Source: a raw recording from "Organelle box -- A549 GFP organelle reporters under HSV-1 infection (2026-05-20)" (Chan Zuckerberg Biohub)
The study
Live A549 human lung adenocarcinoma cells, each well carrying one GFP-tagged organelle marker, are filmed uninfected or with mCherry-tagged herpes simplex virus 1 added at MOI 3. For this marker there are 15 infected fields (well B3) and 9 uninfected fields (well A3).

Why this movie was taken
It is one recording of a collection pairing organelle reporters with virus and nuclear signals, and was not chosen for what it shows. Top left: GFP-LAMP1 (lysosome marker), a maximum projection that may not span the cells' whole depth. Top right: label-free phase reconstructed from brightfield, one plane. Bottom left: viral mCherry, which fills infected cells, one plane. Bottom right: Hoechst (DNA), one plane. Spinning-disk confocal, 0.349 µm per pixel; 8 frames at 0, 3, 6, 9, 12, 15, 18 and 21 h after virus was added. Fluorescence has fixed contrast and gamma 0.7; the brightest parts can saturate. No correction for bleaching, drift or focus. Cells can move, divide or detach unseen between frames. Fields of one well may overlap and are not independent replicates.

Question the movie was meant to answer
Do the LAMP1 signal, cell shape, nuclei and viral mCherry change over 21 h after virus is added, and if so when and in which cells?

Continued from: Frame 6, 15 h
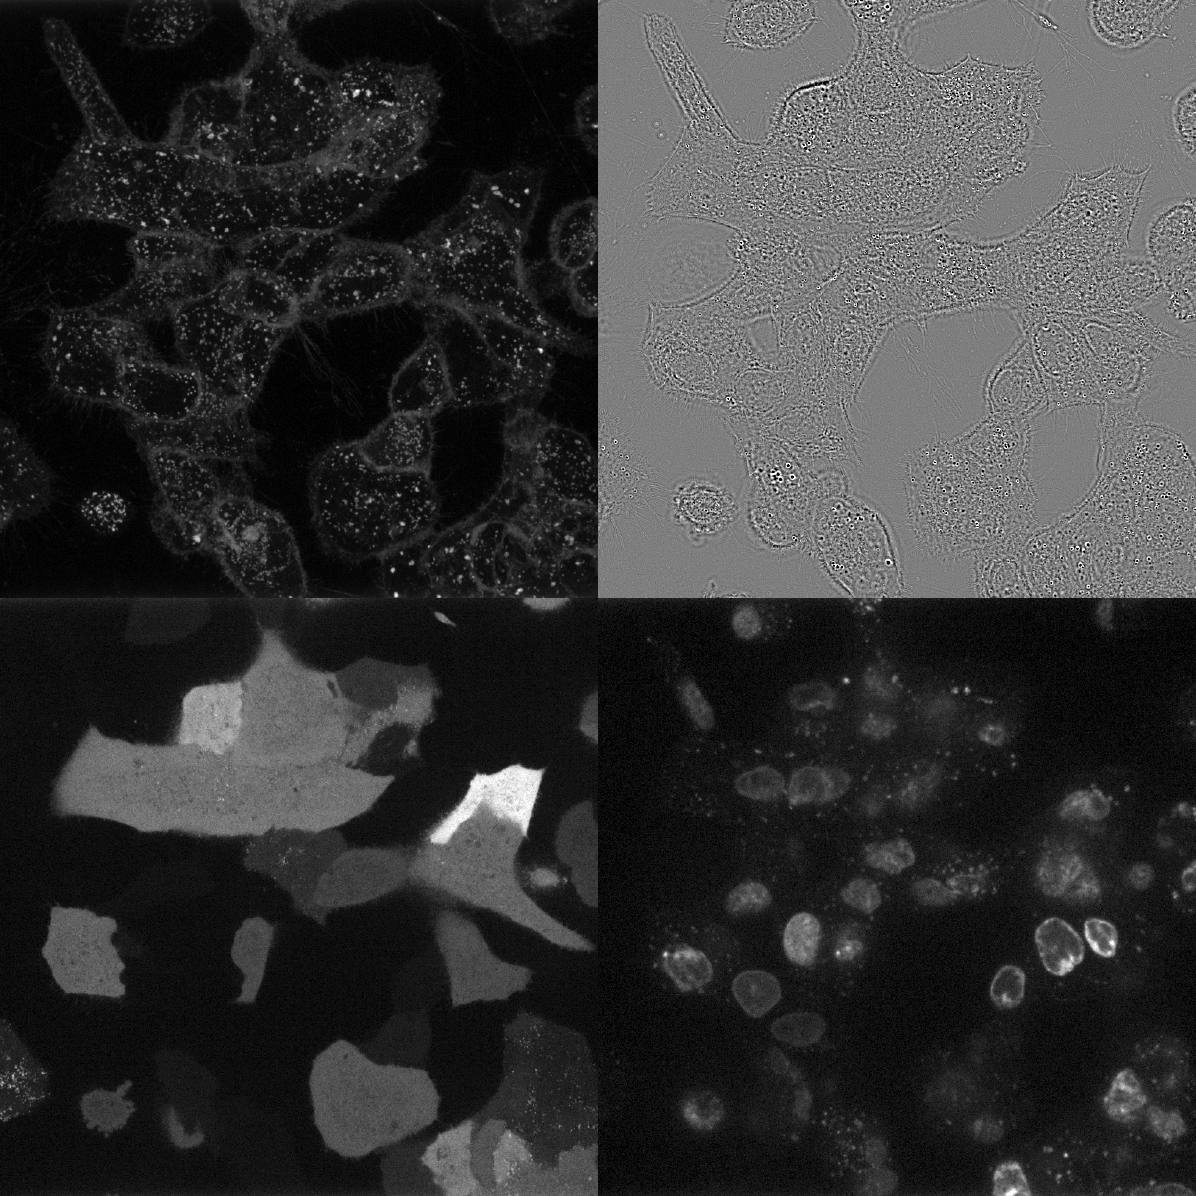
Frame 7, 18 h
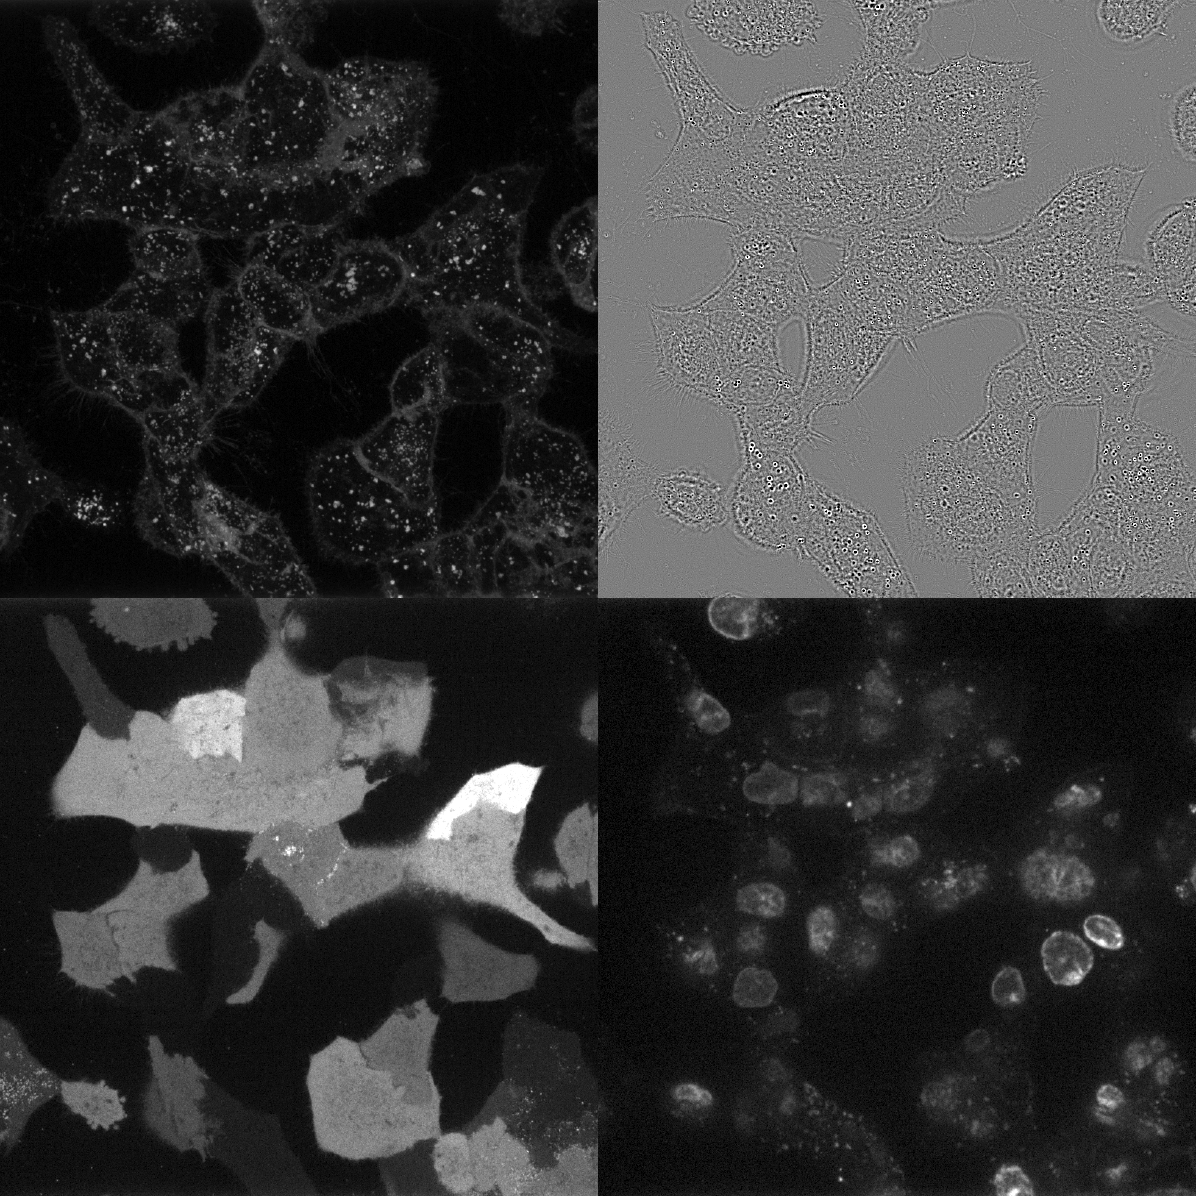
Viral gene expression is still recruiting cells. In the left-centre group, neighbours that were almost dark at 15 h now match the first positive cell. This supports the earlier reading that dim cells with marginated chromatin were already infected. The dim partner of the large lower-centre cell, the isolated upper-left cell and the slender cell below it have also gained mCherry.

Such rapid equalization could also mean cytoplasm is passing through fusion openings, but the fine boundaries between these pairs and the brightest cell's sharp step favour largely separate cytoplasms. The long lower broad cell is the exception: it still shows no internal boundary, and about four nuclei now stand clearly in a row inside it, strengthening fusion with its former neighbour. Two central cells are nearly equal, with mCherry puncta in one and along what looks like their border; these may be aggregated reporter, endocytosed material or virus-related assemblies.

One positive cell beside strongly rimmed nuclei gains little mCherry, so reporter level and nuclear change are not tightly coupled. LAMP1 bodies remain coarse, and one central positive cell now clusters them, consistent with endolysosome redistribution. The upper-left cell has spread and the beaded lower-left cell has elongated, so rounding is partly reversible.

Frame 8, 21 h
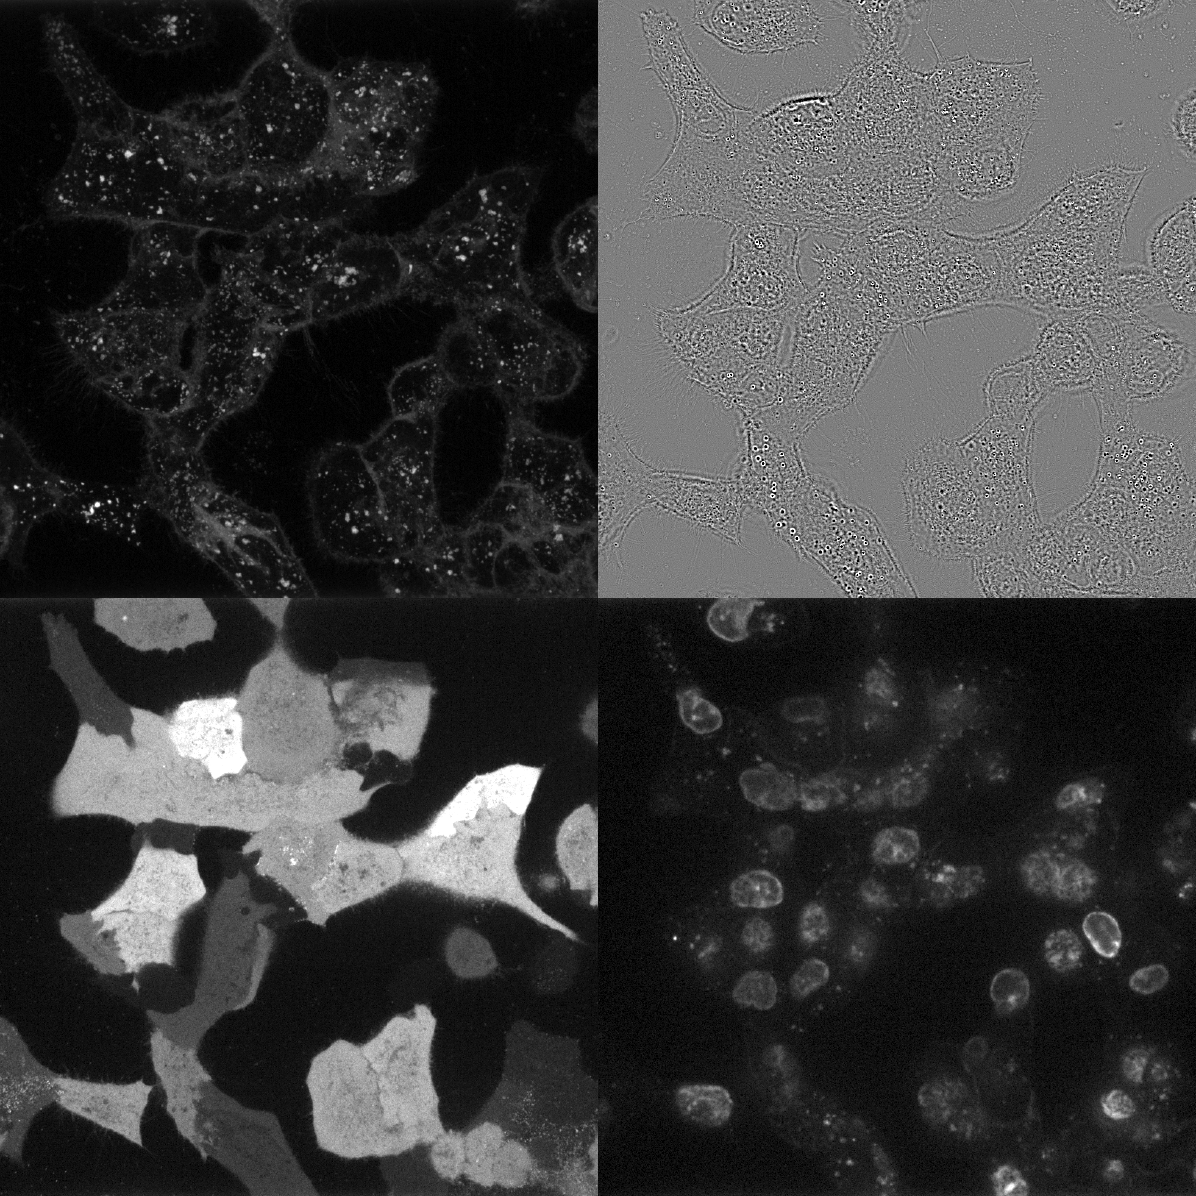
Infection is still recruiting late cells while the sheet stays attached. The elongated cell between the left-centre pair and the central cells, nearly dark at 18 h, now fills with mCherry; slow first-round infection or second-round spread from early producers could explain this. In the left-centre pair only the later cell has brightened, more than doubling and overtaking the first, which has almost stopped rising. The two central cells, equal at 18 h, have also drawn apart. Such divergence argues against open cytoplasm between these pairs. The large lower-centre partners now match across a fine boundary, while the long upper cell remains undivided around its row of nuclei, so fusion is probably local rather than widespread.

Shape responses diverge: the lower-left beaded cell has spread to bridge neighbours on both sides, its nucleus also looking broader. The positive cell beside the strongly rimmed nuclei has instead contracted, its area in this plane falling from about 640 to 245 µm², without gaining mCherry concentration, and its nucleus has shrunk, exchanging a DNA rim for scattered clumps. This may be late-stage collapse or early death. Marginated or clumped DNA persists in many other nuclei.

LAMP1 bodies stay coarse, and the central cell keeps its cluster, now near dark, mCherry-excluding spots that may be swollen endolysosomes or other vacuoles. Streaked LAMP1 persists in a lower-edge cell, suggesting elongated compartments or membrane folds. No widespread lysis is visible by 21 h.

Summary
HSV-1 takes over a cell from its nucleus: known work shows that it expresses genes in a cascade, replicates DNA in nuclear compartments and takes envelopes from cytoplasmic membranes. At 0 h these A549 cells form a nearly continuous sheet with dispersed GFP-LAMP1 puncta and no viral mCherry. At 3 h one cell rounds around condensed chromatin, then probably completes division by 6 h. Viral expression becomes barely detectable at 6 h, is strong in one cell at 9 h and widespread but uneven by 12 h. Late cells join through 21 h, from slow first-round infection or spread. From 9 h, DNA gathers at the nuclear rim or in clumps, probably displaced by replication compartments. The sheet opens small gaps at 6 h and retracts into cords covering about two-thirds of the field by 15 h, though some cells later re-spread. Between 12 and 15 h one broad cell probably fuses with a neighbour. LAMP1 bodies become fewer and coarser from 12 h onward, suggesting endolysosome fusion, swelling or clustering. Many infected cells remain attached at 21 h, without widespread lysis.

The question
Yes, all four change. Viral mCherry is clearest: absent at 0 and 3 h, marginal at 6 h, strong in one cell at 9 h, widespread at 12 h and brighter at 15 to 21 h. Nuclei show marginated or clumped DNA from 9 h, in positive cells and some dim ones. Cell shape changes from 6 h, including in cells without visible mCherry. LAMP1 coarsens in some positive cells at 12 h and many cells by 15 h, and the brightest cell keeps its large bodies to 21 h. Three uninfected fields from another well showed no diffuse mCherry and closed their gaps instead of opening them. Their LAMP1 puncta also faded and thinned out but showed no comparable coarsening. Retraction and coarsening therefore accompany infection here, while loss of puncta and Hoechst dimming occur partly without it. The comparison is limited because the control sheets started sparser and some control fields overlap.

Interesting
First, one strongly rimmed nucleus right of centre persists from 12 to 21 h with almost no mCherry in its cell. Viral replication might proceed with poor reporter expression, or the chromatin might respond to stress. The mismatch is fairly certain, its cause is not. ICP4 and ICP8 staining with labelling of new viral DNA would test this.

Second, neighbours behave in two ways. One broad cell and its dim neighbour, separated by a sharp mCherry step at 12 h, share an even, borderless cytoplasm around a row of nuclei from 15 h, making fusion likely with moderate confidence. Other pairs reach equal mCherry yet keep a fine boundary, and two of them diverge again by 21 h, so independent catch-up is likelier there. Photobleaching one partner, or mixing two-colour viruses, would reveal cytoplasmic exchange.

Third, cells at the lower right and left edge carry mCherry puncta over a dim cytoplasm from 9 h, and uninfected fields lack comparably bright ones. Captured virions, engulfed debris or reporter aggregates could explain them. At the lower right at 12 and 15 h they do not coincide with LAMP1, whereas cytoplasmic Hoechst spots coincide strongly, so storage in LAMP1 compartments is less likely there. Confidence in any one explanation is low. Capsid staining, plus blocking uptake or viral DNA synthesis, would help separate them.

